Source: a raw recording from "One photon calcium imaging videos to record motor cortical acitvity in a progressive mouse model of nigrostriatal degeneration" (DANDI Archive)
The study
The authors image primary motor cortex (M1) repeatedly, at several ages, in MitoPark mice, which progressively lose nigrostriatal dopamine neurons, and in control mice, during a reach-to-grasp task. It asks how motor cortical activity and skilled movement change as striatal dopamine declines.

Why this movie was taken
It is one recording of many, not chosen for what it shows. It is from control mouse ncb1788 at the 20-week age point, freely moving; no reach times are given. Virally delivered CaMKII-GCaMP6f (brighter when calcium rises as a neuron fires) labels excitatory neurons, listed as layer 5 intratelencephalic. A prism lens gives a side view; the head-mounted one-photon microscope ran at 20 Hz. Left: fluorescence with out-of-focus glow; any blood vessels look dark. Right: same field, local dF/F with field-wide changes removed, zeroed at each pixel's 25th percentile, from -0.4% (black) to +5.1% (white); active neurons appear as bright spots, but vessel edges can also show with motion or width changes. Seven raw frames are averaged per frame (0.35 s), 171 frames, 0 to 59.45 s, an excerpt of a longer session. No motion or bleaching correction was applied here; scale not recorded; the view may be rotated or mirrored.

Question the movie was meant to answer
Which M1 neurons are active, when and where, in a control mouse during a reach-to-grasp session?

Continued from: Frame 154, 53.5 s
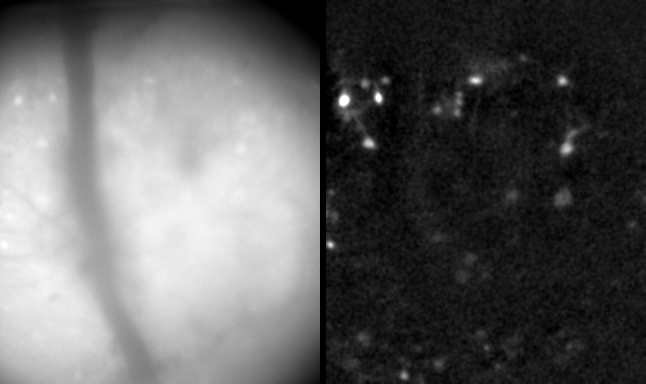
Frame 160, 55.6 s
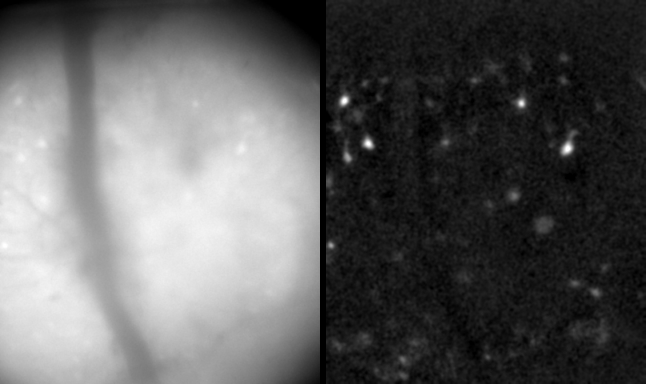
The upper ensemble hands its firing to fewer cells on both sides of the vessel. The upper near-side neighbour, the vertical chain and the bright cell above it all dim by about 54.9 s, while the lower near-side neuron strengthens from 53.9 s and stays bright, probably firing repeatedly. Its slanting process brightens with it to 54.6–54.9 s and widens or forks at its far end. This favours a calcium-filled dendrite of the lower cell. By 55.6 s the process has nearly vanished while the soma, though still bright, has lost more than a third of its own peak in the uncorrected fluorescence. The two therefore fall together, the process more steeply, as expected if a thin dendrite clears calcium faster or spikes invade it less well as firing slows.

The mid-field neuron peaks near 54.6 s and dims as a cell above it climbs to 55.6 s; that cell is another of the four co-active near 9 s. The far-side cell grows strongest from 54.9 s, but the upper part of its "process" was comparably bright at 54.2 s and then faded, so that may instead be a neighbouring cell. Another near-side neuron with a thin upward process emerges at 55.3 s. Vessel-wall contrast stays weak, so sideways movement explains little of this.

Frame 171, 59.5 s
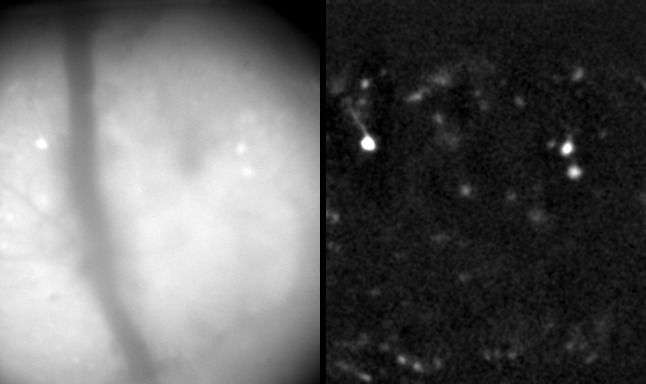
The upper ensemble narrows further, to one dominant near-side neuron and a far-side cell joined by its neighbour. The lower near-side neuron brightens again by 56.3 s and stays very bright to 59.5 s, so it probably keeps firing. Its slanting process returns with it and persists after the outermost cell has faded to a dim spot by 57.4 s, which strengthens the case that it is this neuron's dendrite. The other near-side cell with an upward process dims by 57.0 s, flickers once more at 57.4 s and fades, while a cell higher up fires more briefly, peaking near 58.1 s.

Beyond the vessel, the far-side cell stays active; a neighbour just below it appears by 58.1 s and is bright by 59.5 s, also in the uncorrected fluorescence. These two occupy the positions of the close pair that fired together near 9 s, and the lower one is also where the long-firing cell lay at 30 to 36 s, so a familiar pair has probably been recruited again, perhaps through shared or recurrent input. The mid-field neuron fires once more, peaking at 56.0 s, and then dims, as does the one above it after a small rebound at 58.1 to 58.4 s.

An elongated streak beside the upper vessel appears as the vessel lumen brightens at 57.0 s, but outlasts that change, so it could be displacement or an active process.

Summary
Excitatory neurons in this control mouse's motor cortex, listed as layer 5 intratelencephalic, report recent firing through GCaMP6f calcium signals. Throughout the minute, only a small, changing minority stood clearly above baseline: at most about 18 of some 120 active sites at once, about 6% on average. The initial scattered set faded by 3.8 s. Four cells took turns at 5–7 s, were strongly co-active around 8.7–9.8 s, then diverged, and new ensembles followed near 13.6, 18 and 25 s. Lulls came near 28 s and 50.4 s, each followed by staggered recruitment. Some cells fired briefly, while others probably fired repeatedly: one far beyond the vessel stayed bright from about 29.4 to 36 s. From 43 s, activity concentrated in the upper tissue on both sides of the vessel, ending with one dominant near-side neuron and a far-side pair at 59.5 s. The turnover largely reused the same cells: about half of the sites were active in at least two episodes more than 5 s apart. Shared input, local recurrent excitation and each cell's excitability could together shape this. In-plane tissue movement stayed below about a tenth of a soma's width, enough to alter vessel edges and weak spots but not to make the strongest cells.

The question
The movie answers this partly. It shows where and when strong calcium rises occurred: scattered on both sides of the vessel at 0 s, few cells at 16.4 s, one dominant far-side cell at 35.7 s, strong near-side and upper cells at 46.5 s, and the dominant neuron plus far-side pair at 59.5 s. It cannot relate these to reaching because no reach times are given. Spike counts, steady firing hidden in the baseline, cortical depth and cell identity remain unresolved, as do some weak or blurred spots affected by motion or focus. One control recording cannot show what dopamine contributes.

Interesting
1. The far-side neuron active for six seconds around 30–36 s was also one of the four co-active cells at 8.7 s, the brightest cell at 14–16 s, and half of the final pair. Its partner in that pair was its partner at 8.7 s, and a third of the four returned at 55–56 s. Part of an ensemble may therefore re-form, through recurring input or local connections. I am confident of the recurrence, less so of the cause. Motion-corrected tracking across sessions, aligned to behaviour, followed by targeted electrophysiology could test it.

2. The lower near-side neuron's slanting process brightened with its soma, nearly vanished at 55.6 s when the soma had lost more than a third of its brightness, and returned with it within about a second. It is probably a dendrite whose calcium falls more steeply, through faster clearance or weaker invasion by spikes, though focus changes could contribute. In layer 5 visual cortex neurons, dendritic transients are faster than somatic ones, and many somatic events attenuate before reaching the tuft (PMC6974354). Two-photon imaging of soma and dendrite in sparsely labelled cells would test this here.

3. Neighbouring cells often became active within the same second but peaked separately, as near 18 and 44 s. Across the movie, sites within about one to two and a half soma widths were weakly correlated (mean 0.07, against about zero after time-shuffling), and farther pairs almost not at all. Local subnetworks may share input. My confidence is low to moderate, because scattered light and focus shifts could mimic clustering. Source extraction and single-cell optogenetics could test it.

